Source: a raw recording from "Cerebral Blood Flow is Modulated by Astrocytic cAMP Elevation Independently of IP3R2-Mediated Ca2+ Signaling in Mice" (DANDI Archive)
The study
Astrocytes wrap the brain's blood vessels. The authors ask whether raising astrocyte cAMP changes vessel diameter, and whether this needs calcium release through the IP3 receptor type 2 (IP3R2). bPAC, a bacterial enzyme that makes cAMP under blue light, was expressed in mouse cortical astrocytes by AAV.

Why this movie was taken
It is one of many recordings comparing IP3R2 knockout and wild-type mice given the same light pulse; it was not chosen for what it shows. An awake male IP3R2 knockout, about 15 weeks old, expresses bPAC. Somatosensory cortex is viewed from above by one-photon macroscope. Albumin-mScarlet labels plasma, so surface vessels are bright; cAMP and calcium are not shown. Left: fluorescence. Right: smoothed change from the first 14 s, -5% (black) to +5% (white), mid-grey none. Bright lines along both walls mean widening, dark lines narrowing, one of each movement. Clip 0 to 89.4 s, 150 frames about 0.6 s apart, each averaging 3 raw frames; excerpt of a longer recording. Blue light 14.2 to 15.2 s; its camera leak can dim all vessels then. Small sideways shifts were corrected and broad brightness changes divided out; background bleaching can still mimic slow, even vessel brightening. Scale not recorded.

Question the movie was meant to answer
Does vessel diameter change after the light pulse in a mouse lacking IP3R2, and if so in which vessels, which direction and when?

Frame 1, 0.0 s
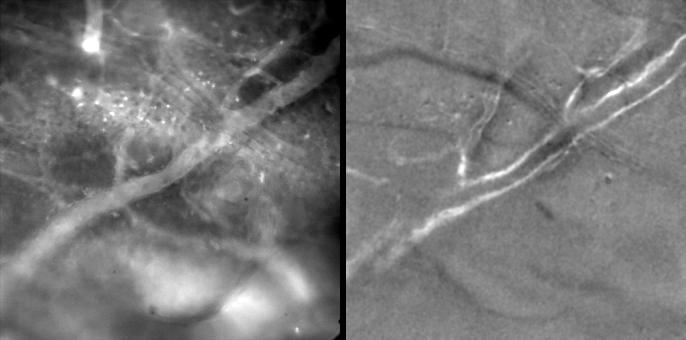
The pial vessels on the surface of somatosensory cortex are filmed here, filled with albumin-mScarlet plasma. A large trunk crosses the field and gives off finer branches; it is probably an artery, because its calibre is mobile, though flow direction is not shown. Arterial diameter is set by a ring of smooth muscle: calcium drives contraction, while cAMP, potassium and nitric oxide generally relax it. Astrocyte endfeet wrap vessels within the cortex and line the surface beneath the pial ones, so they can release signals that reach this muscle. The blue pulse at 14.2 s should make bPAC raise cAMP inside astrocytes. Without IP3R2, their main internal calcium release route is missing, so any vessel response would have to manage largely without it.

No light has been given, yet the trunk is already wider than its average for the first 14 s, with bright lines along both walls, and its side branches also show bright edges. The smooth muscle is therefore relatively relaxed now and must be more contracted later in the baseline. Spontaneous vasomotion or an arousal or movement episode in this awake mouse could explain it. The broad dark band crossing the trunk lacks paired edges, so it reports lower plasma signal or a focus change rather than clear narrowing. This moving baseline means that a later dilation must be judged against spontaneous swings.

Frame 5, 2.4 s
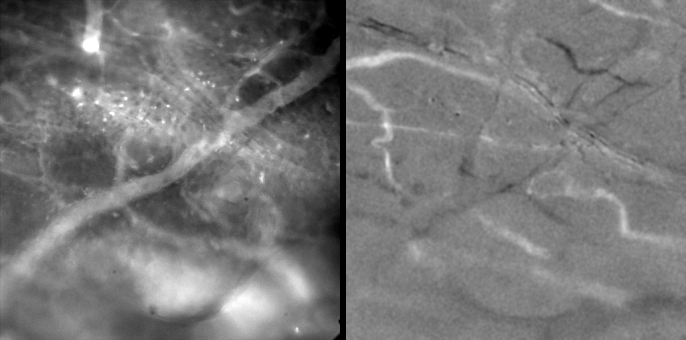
The trunk's smooth muscle regains tone over this interval, still well before the light. The bright lines along both walls are weaker by 0.6 s, nearly gone by 1.2 s and absent by 1.8 s, so the trunk has narrowed back to about its baseline average. Its side branches also lose their bright edges, and some fine branches turn dark, suggesting that they too narrow or lose plasma signal. A fall this quick fits the end of a transient dilation, perhaps tied to movement or arousal, with noradrenaline one possible constrictor.

The dark band is better read as a separate vessel crossing the trunk, possibly a vein, because it continues on both sides. Between 1.8 and 2.4 s, part of it and several winding vessels abruptly turn bright as single lines. That could mean more plasma or fewer red cells in them, or small-vessel widening, but the paired light and dark streaks at the crossing point to tissue movement or a focus shift as well.

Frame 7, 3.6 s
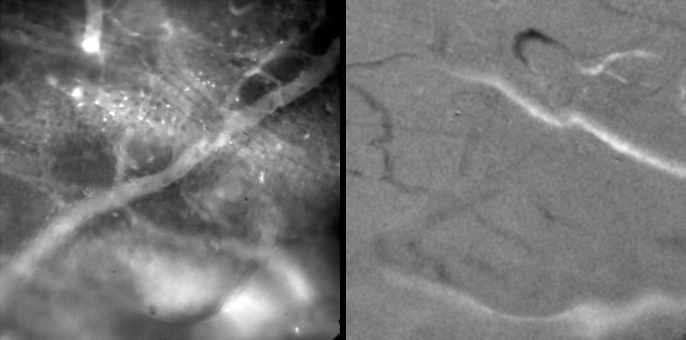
Blood of uneven composition is flowing through the crossing vessel and several winding ones, while the trunk holds its calibre. In the crossing vessel, a bright stretch starts on one side of the trunk, reaches the crossing by 3.0 s and lies mainly beyond it by 3.6 s, leaving near-baseline or dim lumen behind. It fills the lumen without paired wall lines, so it is probably a plasma-rich packet with fewer light-absorbing red cells. Near the trunk's upper branches, a dark packet passes into a looping vessel with bright blood behind it. A winding vessel below the trunk flips from bright to dark in 0.6 s, too fast and too reversible for muscle tone. At this sampling, flow direction is only probable.

The ordered advance of the packet shows moving blood rather than a general focus change. The fine parallel streaks at the crossing stay in place and are largely gone by 3.6 s, so slight tissue movement at 2.4 to 3.0 s probably contributed to them. The trunk shows only slight dimming and no paired wall change, so its baseline tone is steady.

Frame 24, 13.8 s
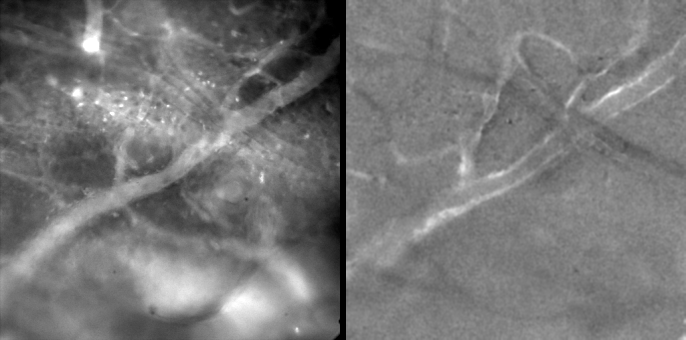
The presumed artery cycles through small contractions and relaxations before any light arrives. Both walls darken slightly at 6.6 s, a narrowing of about 2%, and the trunk is about 1 to 2% wide by 8.4 s. By 10.2 s both walls are dark again, and so are the side branches, showing that the muscle has contracted by about 3%. The lines fade by 12.0 s, and by 13.8 s both walls and several branches are clearly bright, the trunk being about 4% wider than its baseline average. Vasomotion in awake mouse cortex is usually placed at 0.05 to 0.25 Hz [PMC12361817]; these swings, roughly 3 s apart, are slightly faster, so small arousals or movements could also drive them. bPAC cannot explain them, and dilation already under way at the pulse will confound any early response.

The crossing vessel shows lumen-wide swings instead, probably from changing red cell content. A dark packet at the loop's bend at 7.2 s lies in the limb joining this vessel by 8.4 s, suggesting that the loop drains into it and strengthening its identity as a vein.

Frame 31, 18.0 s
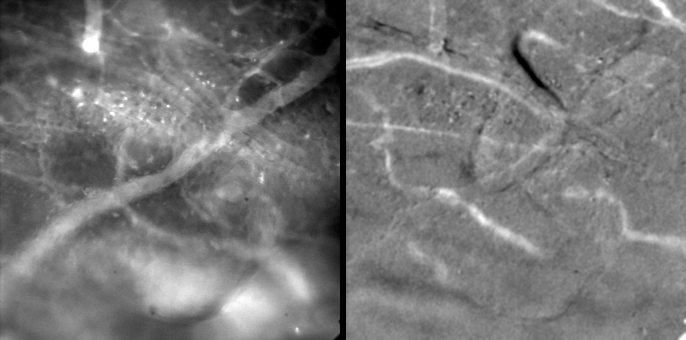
The presumed artery dilates briefly after the light, then regains tone by 18.0 s. Its slight widening at 13.8 s has already shrunk at 14.4 to 15.0 s, when light leak may flatten contrast. It then widens along both walls from 15.6 s to a peak at 16.2 s, about 8 to 13% above baseline and 2 s after pulse onset. The side branches brighten too, and by 17.4 s the trunk is narrowing. One such swing could be chance, because a similar dilation was present at 0 s. However, other mice given the same pulse, wild type included, show a brief dilation at this same moment, so a response locked to the pulse is likelier. Its source is open: astrocyte cAMP is one candidate, but light alone can relax arteriolar muscle in animals without light-sensitive proteins [PMC5290324], and the flash could also arouse the mouse.

In the looping vessel, a dark, probably red-cell-rich packet enters from the upper branches at 14.4 s, rounds the bend and descends toward the crossing vessel by 18.0 s, with brighter blood behind. That strengthens the draining-vein reading. As the trunk narrows, the crossing vessel and several winding ones turn bright along their lumens, as at 2.4 s, probably from another plasma-rich surge.

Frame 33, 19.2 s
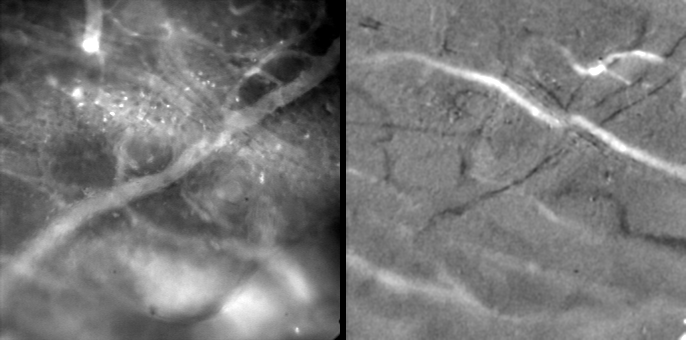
The presumed artery contracts slightly, while a plasma-rich surge passes through the crossing vein. Four to five seconds after the pulse began, the trunk's upper segment gains thin dark lines along both walls. Farther along, mainly one wall darkens, so narrowing is clear only in part of the trunk. This extends the tone recovery seen at 18.0 s and gives no sign of a sustained bPAC dilation yet, though astrocyte cAMP could act more slowly.

In the crossing vein, bright blood lies mostly on one side of the trunk at 18.0 s, appears beyond it at 18.6 s and is strong on both sides by 19.2 s. This is the same direction as near 3 s, making that flow direction more credible. The loop's dark packet thins out toward the junction, consistent with drainage there. Winding vessels flip from bright to dark within 0.6 s, while an upper branch turns bright; such changes probably reflect red cell content rather than muscle tone.

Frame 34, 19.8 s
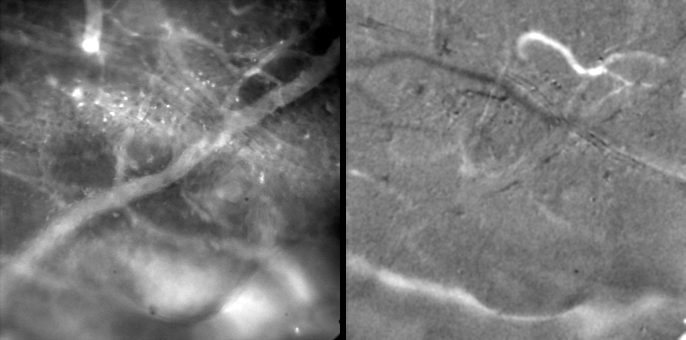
The draining vessels pass on their plasma-rich surge while the presumed artery returns to about its baseline calibre. In the crossing vein, the bright blood of 19.2 s has given way to darker, probably red-cell-rich blood from the upstream end to the trunk, leaving only a faint bright remnant farther downstream. A small tributary joining the vein upstream also turns dark, so mixed inflows probably set this vein's changing composition.

In the loop, a bright front leaves the upper branches and rounds the bend within 0.6 s, while one feeder dims behind it. This supports flow toward the crossing vein. A large vessel below the trunk also brightens along its lumen, and the bright stretch lengthens, probably as another plasma-rich packet.

The trunk's dark wall lines have mostly faded, so the contraction I described at 19.2 s was at most slight and brief, perhaps partly movement. No sustained bPAC response is visible 5.6 s after pulse onset.

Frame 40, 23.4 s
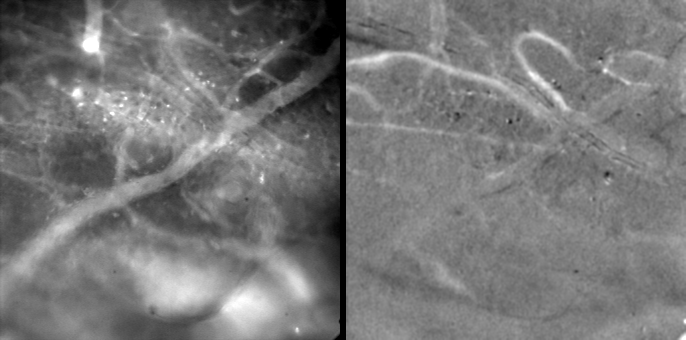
The loop empties its plasma-rich blood into the crossing vein, while the presumed artery shows no sustained dilation 9.2 s after pulse onset. The bright front reaches the junction by 20.4 s. By 21.0 s it continues downstream as a narrow strip along the vein's loop side, as expected when merging venous streams run side by side with little mixing. This is the best evidence yet that the loop drains there. The upper limb then fades while the lower stays bright, so the packet's tail is following.

The vein's own dark packet passes beyond the trunk by 20.4 s; brighter blood follows at 21.6 s, and another bright stretch enters upstream at 23.4 s. These lumen-wide changes probably reflect red cell content. The trunk widens slightly at 20.4 s, by about 1 to 3%, and otherwise shows only faint, mostly one-sided wall lines, so its calibre soon settles near baseline.

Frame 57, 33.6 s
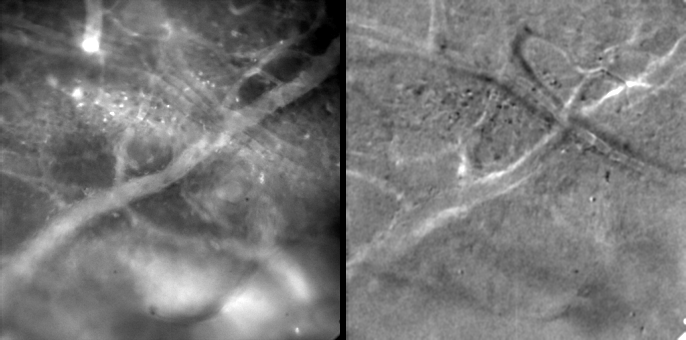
The presumed artery now relaxes in repeated short swings rather than one steady dilation. Both walls brighten by 25.2 s, 11 s after pulse onset, along with the branch that leaves near the crossing, as the trunk widens by about 3 to 6%. The lines fade by 27.0 s, and dark edges at 28.2 s mark a constriction of about 2 to 3%. A weaker dilation peaks at 30.6 s, then mainly one-sided lines at 31.8 s could be a small tissue shift. By 33.6 s the trunk and its branches are wide again, by about 2 to 7% and most below the crossing. The smooth muscle swung like this before the light, so spontaneous vasomotion or arousal explains the pattern at least as well as astrocyte cAMP; a bPAC contribution to the latest dilation remains possible if it persists.

The crossing vein darkens along its lumen at 33.6 s as the artery dilates, as at 0 and 16.8 s. Faster inflow could be bringing red-cell-rich blood, but the vein stayed slightly bright during the 25.2 s dilation, so the link is loose. The loop keeps passing alternating dark and bright packets, again travelling from the upper branches toward the vein.

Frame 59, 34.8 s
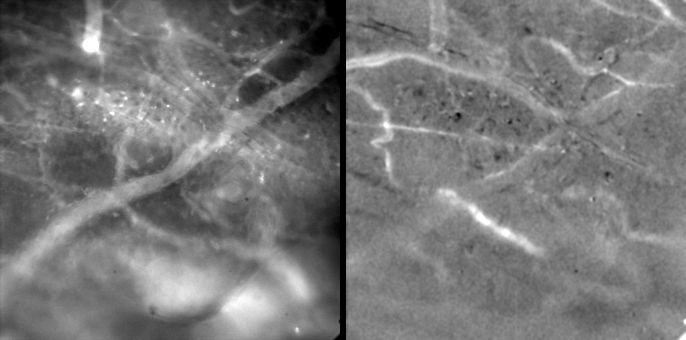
The presumed artery regains tone within about 1.2 s, so the dilation I left open to bPAC did not persist. Both walls are still bright but weaker at 34.2 s; by 34.8 s only one wall near the crossing stays bright, and the side branch has faded. That favours another brief vasomotor or arousal-linked swing over a sustained cAMP effect 20.6 s after pulse onset.

The draining vessels now fill with brighter, probably plasma-rich blood. The crossing vein is faintly bright at its upstream end at 34.2 s and bright nearly to the trunk at 34.8 s, while a bright stretch leaves the upper branches into the loop. A branch below the trunk, a winding vessel and a long straight one also brighten along their lumens. The same pairing with trunk narrowing occurred at 2.4 and 18.0 s. Near-simultaneous brightening of separate vessels suggests a shared flow change, perhaps after movement, though a focus shift could contribute.

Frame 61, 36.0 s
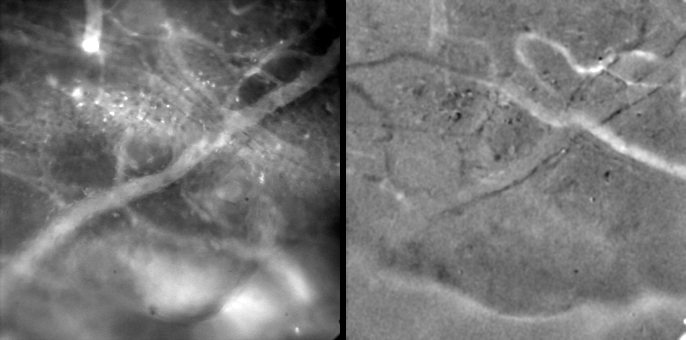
The crossing vein carries its plasma-rich packet past the artery, while the artery's tone recovery continues into slight constriction. In the vein, bright blood fills the upstream stretch to the trunk by 35.4 s and is only faint beyond it. By 36.0 s it is strong downstream, and darker, probably red-cell-rich blood has entered behind. The loop's bright front meanwhile reaches the bend and starts down the limb toward the vein. These ordered advances favour moving blood over the focus shift I allowed at 34.8 s, at least in these two vessels.

The winding vessel clears from bright to dark, keeping a short bright remnant near the trunk, and the branch below the trunk loses its signal within 0.6 s, as expected of passing packets.

The trunk's upper segment gains thin dark lines on both walls, but below the crossing mainly one wall darkens, so narrowing is convincing only in part and slight movement may contribute. No sustained bPAC dilation is visible 21.8 s after pulse onset.

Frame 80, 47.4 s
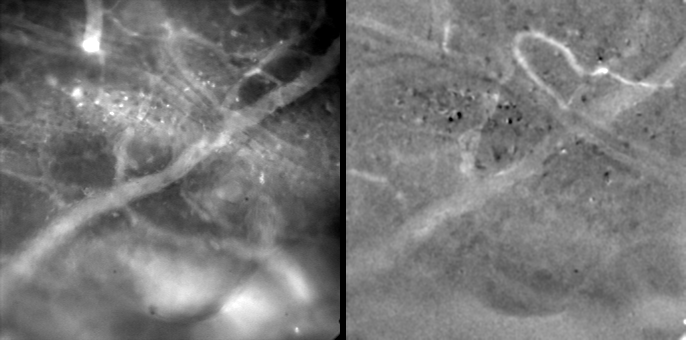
The presumed artery keeps making small swings around baseline, with no clear dilation 33 s after pulse onset. Its dark wall lines weaken by 37.8 s, and at 39.0 s the trunk below the crossing is slightly wide, by about 3 to 4%, with little change above it. At 43.2 and 45.0 s both walls of the upper trunk lie slightly inward, a narrowing of about 2 to 4%. Meanwhile its lumen brightens slowly and evenly, by about 1% in all, a rise that began earlier and ignores these swings. Background bleaching can produce that look, so it is not evidence of widening.

The loop delivers three bright, probably plasma-rich packets to the crossing vein. The first reaches the junction at 37.8 s, the second rounds the bend at 39.6 s and enters the vein as a side strip by 42.0 s, and the third fills the loop by 47.4 s. One thin feeder stays bright while blood beyond its junction alternates, so changing flow from the second feeder, perhaps richer in red cells, probably makes the packets. The vein's own swings become weaker.

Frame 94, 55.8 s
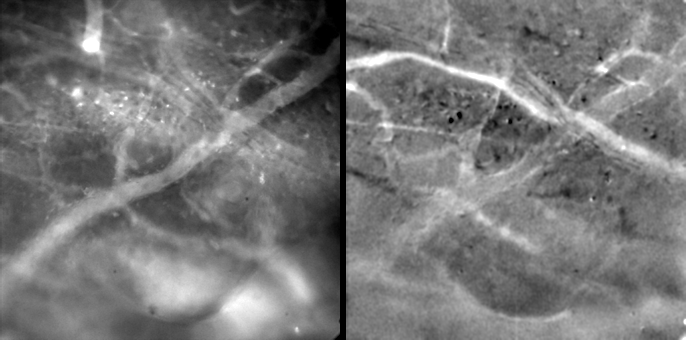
The loop keeps sending plasma-rich packets to the crossing vein until its feeders seem to swap. Packets fill its upper limb at 50.4 s and its lower limb at 51.6 s, and another enters at 52.8 s and rounds the bend by 54.6 s. At 55.8 s the steadily bright thin feeder has faded, a neighbouring upper branch is bright and the loop is near baseline, so inflow has probably been redistributed.

Within 1.2 s the crossing vein turns bright on both sides of the trunk, with several winding vessels. A shared flow change, perhaps arousal- or movement-linked, could flush plasma-rich blood through them, though stronger fine streaks at the crossing suggest tissue movement contributes.

The presumed artery narrows slightly at 49.2 s, by about 2 to 4%, returns to baseline and is about 3% wide at 55.8 s, when faint wall lines appear. No lasting dilation is established 41.6 s after pulse onset. Its even lumen brightening simply stays near 1% apart from small fluctuations, so it still fits slow background bleaching.

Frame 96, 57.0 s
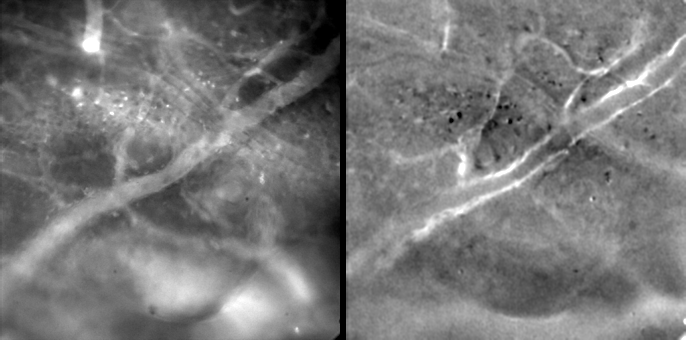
The presumed artery dilates quickly along both sides of the vein crossing, by about 7 to 11%, well beyond the swing at 33.6 s and close to the dilation at 16.2 s. At 55.8 s its walls were only faintly marked; by 56.4 s both are bright, and at 57.0 s the lines remain strong and continuous except at the crossing, where the vein overlaps. The side branches near the crossing and below it brighten too, so smooth muscle probably relaxes across much of this tree. This begins about 42 s after pulse onset and develops in roughly a second, resembling the earlier swings, so vasomotion or arousal is the simpler explanation. A late bPAC effect would gain support only if the width persists.

The crossing vein passes its plasma-rich blood on. At 56.4 s it has thinned upstream but is still strong beyond the trunk, and by 57.0 s only a faint downstream remnant is left, as expected of a passing packet. The loop refills from its upper branches to the bend. The fine streaks at the crossing weaken, consistent with a brief tissue movement.

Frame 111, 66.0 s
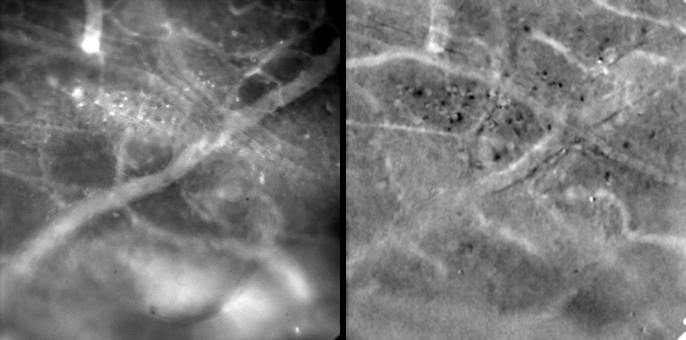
The presumed artery regains tone by 58.8 s, then makes its longest dilation so far, lasting about 5 s. It is about 4% wide by 61.2 s, widens further with the side branches by 63.0 s and peaks at 63.6 to 64.2 s, about 5 to 12% above baseline, as large as the widening at 57.0 s. By 66.0 s it is back near baseline. One wall looks stronger at 64.8 s and the opposite wall is dark at 66.0 s, so a small tissue shift accompanies this dilation, but both walls clearly move outward. The stepwise rise and full recovery, 46 to 52 s after the pulse began, fit an arousal or movement episode or stronger vasomotion better than a lasting bPAC effect.

In the loop, a dark packet occupies the lower limb at 58.8 s while plasma-rich blood fills the upper. At 60.0 s both feeders are bright, most strongly where they join, and by 61.2 s bright blood reaches the vein, supporting feeder mixing as the packet source.

The crossing vein brightens at 60.0 s and, upstream with several other vessels, at 66.0 s, each time after the artery narrows. That repeats the earlier pairing, probably a shared flow change.

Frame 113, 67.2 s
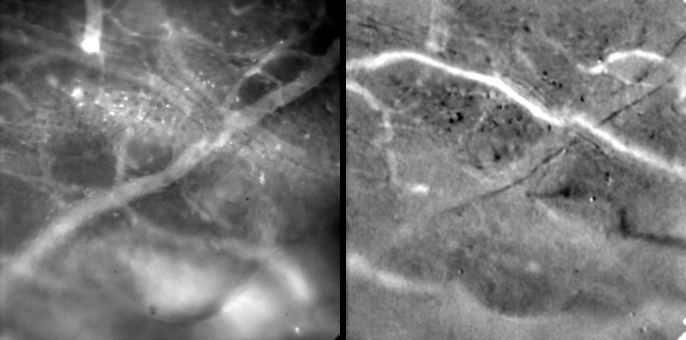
The crossing vein carries a strong, probably plasma-rich surge past the artery, the brightest so far and slightly above those at 36.0 and 55.8 s. Bright blood fills the vein upstream of the trunk at 66.0 s, continues more faintly beyond it at 66.6 s and is strong on both sides by 67.2 s, in the same direction as before. A small curved vessel beside the crossing turns from bright to dark meanwhile, so a focus change or general brightening cannot explain everything.

The winding vessel and the branch below the trunk brighten together, then mostly clear by 67.2 s, leaving a short bright remnant near the trunk. This repeats the sequence at 36.0 s, so their blood content probably shares one flow disturbance. A packet in the loop reaches the bend as its upper limb fades behind.

The presumed artery contracts by about 3% after its long dilation. Both walls move inward in the upper trunk, while below the crossing mainly one wall darkens, so tissue shift contributes there. It shows no sustained dilation 53 s after pulse onset.

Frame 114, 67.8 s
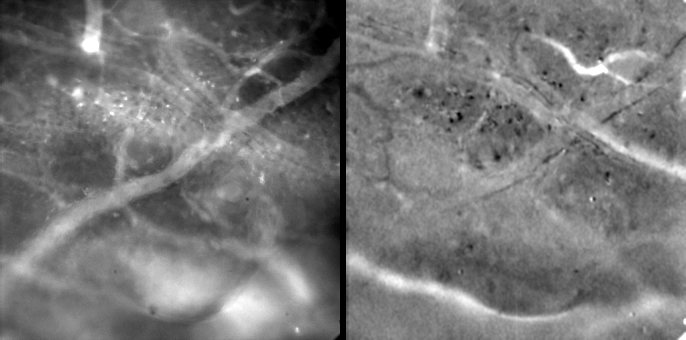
The crossing vein flushes its plasma-rich surge downstream within 0.6 s. Bright blood filled it on both sides of the trunk at 67.2 s. Now the upstream stretch is close to baseline, and a weaker bright remnant lies mainly beyond the crossing, so darker, probably red-cell-rich blood has followed. The winding vessel clears too, turning from bright to slightly dark. Meanwhile the dark branches below the trunk return to near baseline. Opposite changes in separate vessels are hard to explain by one focus shift, although fixed streaks sharpen at the crossing and suggest slight tissue movement.

In the large vessel below the trunk, the bright stretch lengthens well along the lumen, as at 19.8 s. A new packet runs from the loop's feeder junction toward the bend, fading behind it in one feeder while the other stays bright.

The presumed artery stays slightly contracted, by about 2 to 4%, clearest in the upper trunk, where both walls remain inward. This is the opposite of a lasting bPAC dilation 53.6 s after pulse onset.

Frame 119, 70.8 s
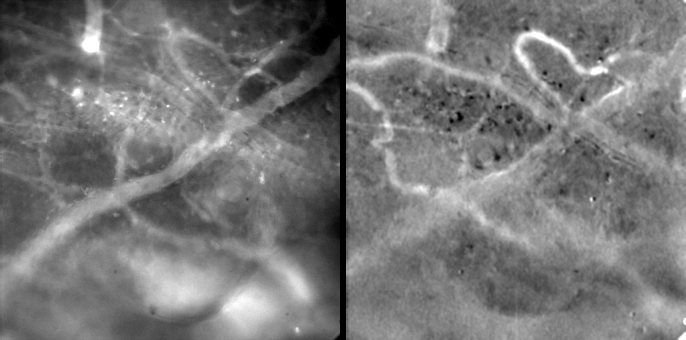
The presumed artery relaxes from its narrowest state so far, while the loop completes a full delivery to the crossing vein. At 68.4 to 69.0 s the trunk is about 2 to 5% below its baseline width, with both walls inward in the upper part and mainly one wall dark below the crossing. By 70.2 s it is slightly wide, by about 1 to 4%, most clearly below the crossing, where one wall is brighter and tissue shift contributes. It weakens by 70.8 s, giving no sustained bPAC dilation 56.6 s after pulse onset. The whole rebound takes less than 2 s, like earlier swings.

In the loop, one plasma-rich packet rounds the bend at 68.4 s and reaches the vein by 69.6 s, as fresh bright blood enters behind. The vein passes another packet and starts refilling upstream at 70.8 s; sampling may miss faster ones. The large lower vessel clears in order along its lumen, confirming transport.

The winding vessel and the branch below the trunk brighten end to end at 70.8 s; they may be one vein crossing the artery, which would explain their paired changes.

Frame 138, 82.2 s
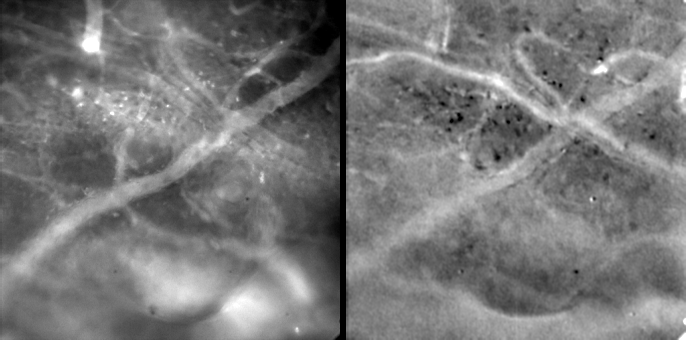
The presumed artery stays within a few percent of baseline while the veins keep passing plasma-rich packets. It narrows slightly at 74.4 s and again at 81.6 s, each time by about 2 to 3%, while the single bright wall at 80.4 s brings almost no change in width and suggests a slight tissue shift. The lumen's mild, even brightening, now nearly 2%, could be plasma content or bleaching. No sustained bPAC dilation is visible 68 s after pulse onset.

The vein first carries the surge that was entering at 70.8 s past the trunk, strong downstream by 72.0 s. In the loop, one packet reaches the junction at 72.6 s. Another fills the bend at 76.8 s and arrives by 78.6 s, when the vein is bright mainly downstream, as expected if the loop supplies that blood. At 82.2 s the loop is near baseline, its feeder junction is bright and a neighbouring arched branch has brightened, so inflow has probably redistributed as at 55.8 s.

Another surge fills the vein past the trunk at 82.2 s, but the winding vessel, cleared since 72.6 s, stays dim, and no clear arterial dilation comes before the slight narrowing at 81.6 s. That weakens my idea of one shared flow change; this surge probably has a more local upstream source.

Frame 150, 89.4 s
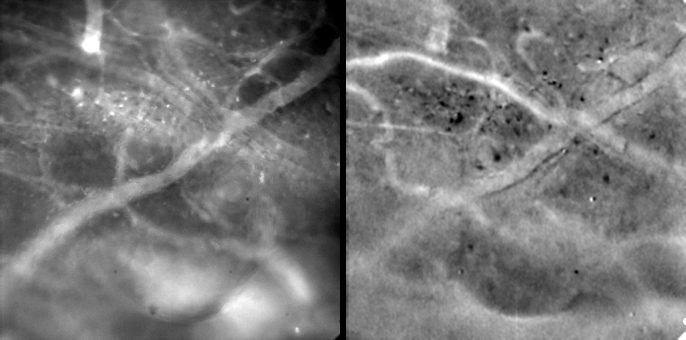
The presumed artery ends the clip with no sustained dilation 75 s after pulse onset. Its upper segment brightens unevenly at 88.2 s without a net widening. By 89.4 s it is about 2 to 4% narrower than baseline, with both walls inward in the upper trunk and mainly one wall dark elsewhere, so slight contraction is likely and tissue shift contributes. Every clear widening reversed within seconds, like those before the light. This single recording cannot show whether missing IP3R2 is why, or confirm that cAMP rose.

In the loop, plasma-rich blood rounds the bend by 83.4 s and enters the vein as a side strip at 84.6 s. A dark stream then lines the bend's outer side beside bright blood, and fills the lower limb at 85.8 s. Two feeders' blood probably runs side by side before red-cell-rich blood follows. Another bright packet starts at 88.2 s.

At 89.4 s the vein refills strongly upstream as the winding vessel brightens up to the trunk and the branch beyond brightens faintly. This partly restores the shared flow change I weakened at 82.2 s.

